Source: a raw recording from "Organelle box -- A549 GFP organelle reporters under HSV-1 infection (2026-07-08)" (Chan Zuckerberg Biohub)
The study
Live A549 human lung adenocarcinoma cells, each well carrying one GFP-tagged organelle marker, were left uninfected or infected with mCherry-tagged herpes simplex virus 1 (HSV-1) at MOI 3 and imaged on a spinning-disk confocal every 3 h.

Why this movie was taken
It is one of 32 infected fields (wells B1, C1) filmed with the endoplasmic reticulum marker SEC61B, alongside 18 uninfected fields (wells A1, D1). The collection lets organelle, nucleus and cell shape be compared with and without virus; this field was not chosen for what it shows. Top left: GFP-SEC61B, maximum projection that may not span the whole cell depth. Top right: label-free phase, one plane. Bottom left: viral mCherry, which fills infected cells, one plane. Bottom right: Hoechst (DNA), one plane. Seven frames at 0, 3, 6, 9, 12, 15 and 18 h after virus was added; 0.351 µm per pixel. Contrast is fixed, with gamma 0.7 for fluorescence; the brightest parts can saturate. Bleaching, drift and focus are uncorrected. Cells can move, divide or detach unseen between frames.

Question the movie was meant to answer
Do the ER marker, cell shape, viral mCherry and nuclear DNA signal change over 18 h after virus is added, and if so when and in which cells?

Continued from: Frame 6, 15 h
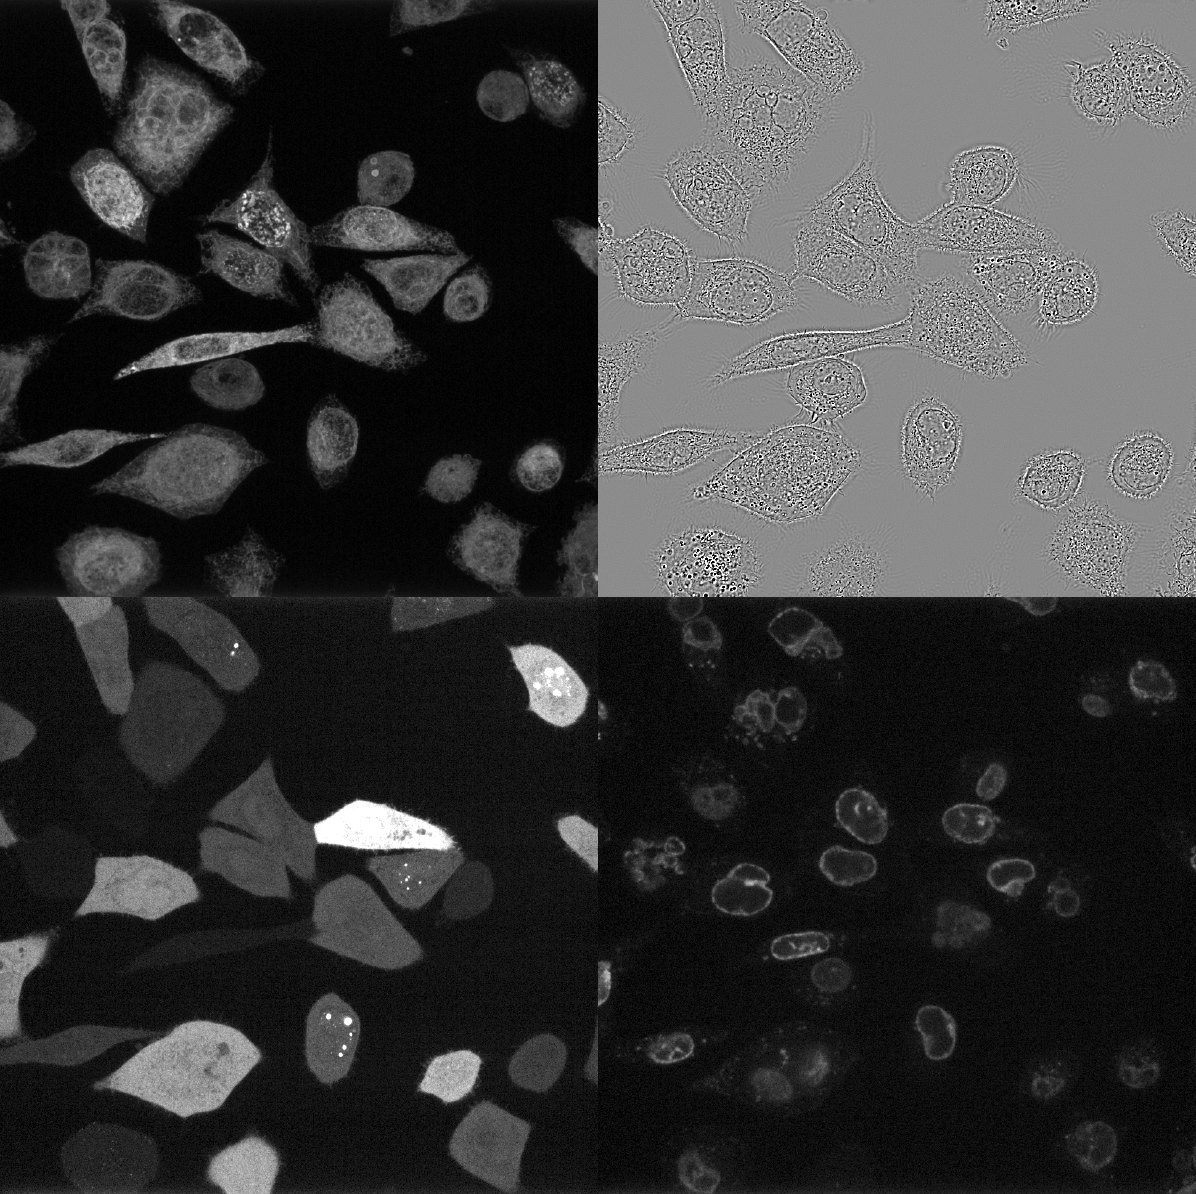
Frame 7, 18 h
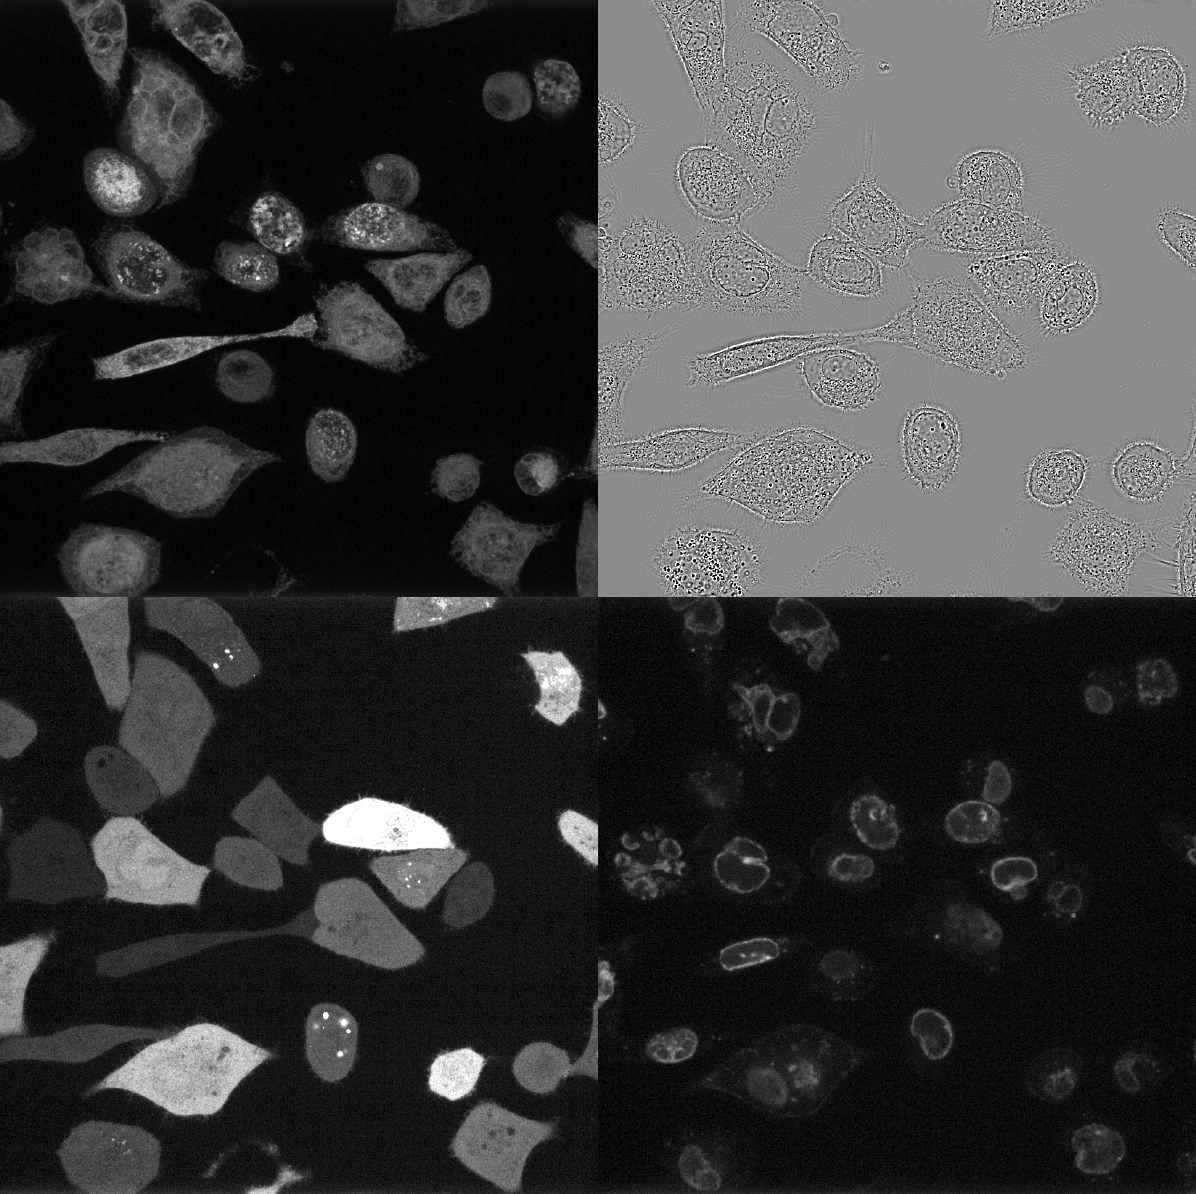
Late infection is now probably reorganising the ER in more cells. SEC61B granules have appeared over the nuclei of the brightest mCherry spindle cell and the left-central positive cell, and fine ones are clear in the lower-central oval cell. The central triangular cell and its lower neighbour have coarser granules and have pulled in their edges. The spindle cell gained granules after dimmer neighbours, and the large bright lower-left cell still lacks them, so reporter level alone does not set the timing. Three rounded, mCherry-dark cells also lack granules, and two uninfected fields show no such nuclear clusters at 18 h, which links the change to infection more than to rounding. The contracted left-hand cell with dense perinuclear SEC61B has become clearly, though modestly, positive.

In the upper-right cell, which has shrunk further, the round mCherry puncta have become irregular patches and the Hoechst rim is now broken speckles, probably late nuclear disruption, though focus could contribute. The strongly positive cell at the lower edge has left only a thin mCherry-bearing margin and trailing material; part of it still touches the field border, so it may have retracted or moved out of view rather than lysed.

Viral expression reaches nearly every cell: the vesicle-rich lower-left cell has gained puncta. The micronucleated left-hand disc has respread and remains only faintly positive, supporting abnormal mitosis.

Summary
HSV-1 expresses its genes in the host nucleus and depends on the ER for its glycoproteins and on the nuclear envelope for capsid exit. At 0–3 h these A549 cells spread with reticular SEC61B, mottled nuclei and no detectable mCherry. From 6 h the population contracted, cell cover falling from about 50% of the field (3 h) to 42% (6 h), 37% (9 h) and 31% (18 h), while two uninfected fields kept spreading. Some cells later respread, so shape marks infection in the population better than in single cells. mCherry was barely detectable at 6 h, clear in a minority at 9 h, in most cells by 12 h and nearly all by 18 h, with large differences between touching neighbours.

From 9 h, and clearly by 12 h, Hoechst in many positive nuclei withdrew into rims around dark interiors, probably because viral replication compartments displaced chromatin. SEC61B gathered into granules over or around some nuclei at 15 h, and more at 18 h. By 18 h the upper-right nucleus had a broken rim, and one strongly positive cell at the lower edge had left only a marginal remnant in view.

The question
Largely answered for this field. Viral mCherry rises from 6–9 h to 18 h, earliest in the left-edge, upper-right, large lower-left and spindle cells. Nuclear DNA is redistributed in many positive cells (9–18 h); Hoechst dimming cannot be read as DNA loss, because uninfected nuclei dim too and rounding shifts focus. SEC61B changes later (15–18 h), in a subset that includes the upper-right, central and spindle cells. Shape changes from 6 h but does not track mCherry cell by cell: three cells are rounded and dark at 18 h. Fields from wells B1 and C1 repeat the contraction, nuclear rims and SEC61B granules; uninfected fields from A1 and D1 show no general contraction, hollow nuclei or granule clusters, and their nuclear counts rise by a third or more while this field's do not. These changes therefore go with virus addition, though only a few fields were compared and virus-preparation medium was not tested alone.

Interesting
1. At 6 h the large lower-left cell lay beside a faintly positive oval cell; from 9 h one mCherry-filled outline holds two nuclei, probably by fusion. It expresses mCherry strongly, yet at 18 h lacks SEC61B granules and its nuclei show no hollow rims. Infection may stall after reporter expression, or the extra cell volume or nuclei may slow it. I am fairly sure of the mismatch, less so of the nuclei, which may be out of focus. Staining for ICP8 and a late glycoprotein, with z-stacks, would test this.

2. Nuclear mCherry puncta enlarge in the upper-right cell (9–15 h) and in the dimmer lower-central oval cell (12–15 h), but the brighter spindle cell has none visible at 12 h; later it saturates and cannot be judged. They could be replication compartments, capsid clusters or reporter aggregates. The growth is clear, the identity unknown. ICP8 and VP5 co-staining, with a polymerase inhibitor, could separate these.

3. One upper-left cell rounds at 6 h, is two cells at 9–12 h and one broad cell with several nuclear compartments at 15 h; the left-hand disc has micronuclei (15–18 h). Failed division or fusion of sisters could explain the first, abnormal mitosis the second; confidence is low. Imaging every few minutes with a membrane marker, in infected and uninfected wells, would decide.

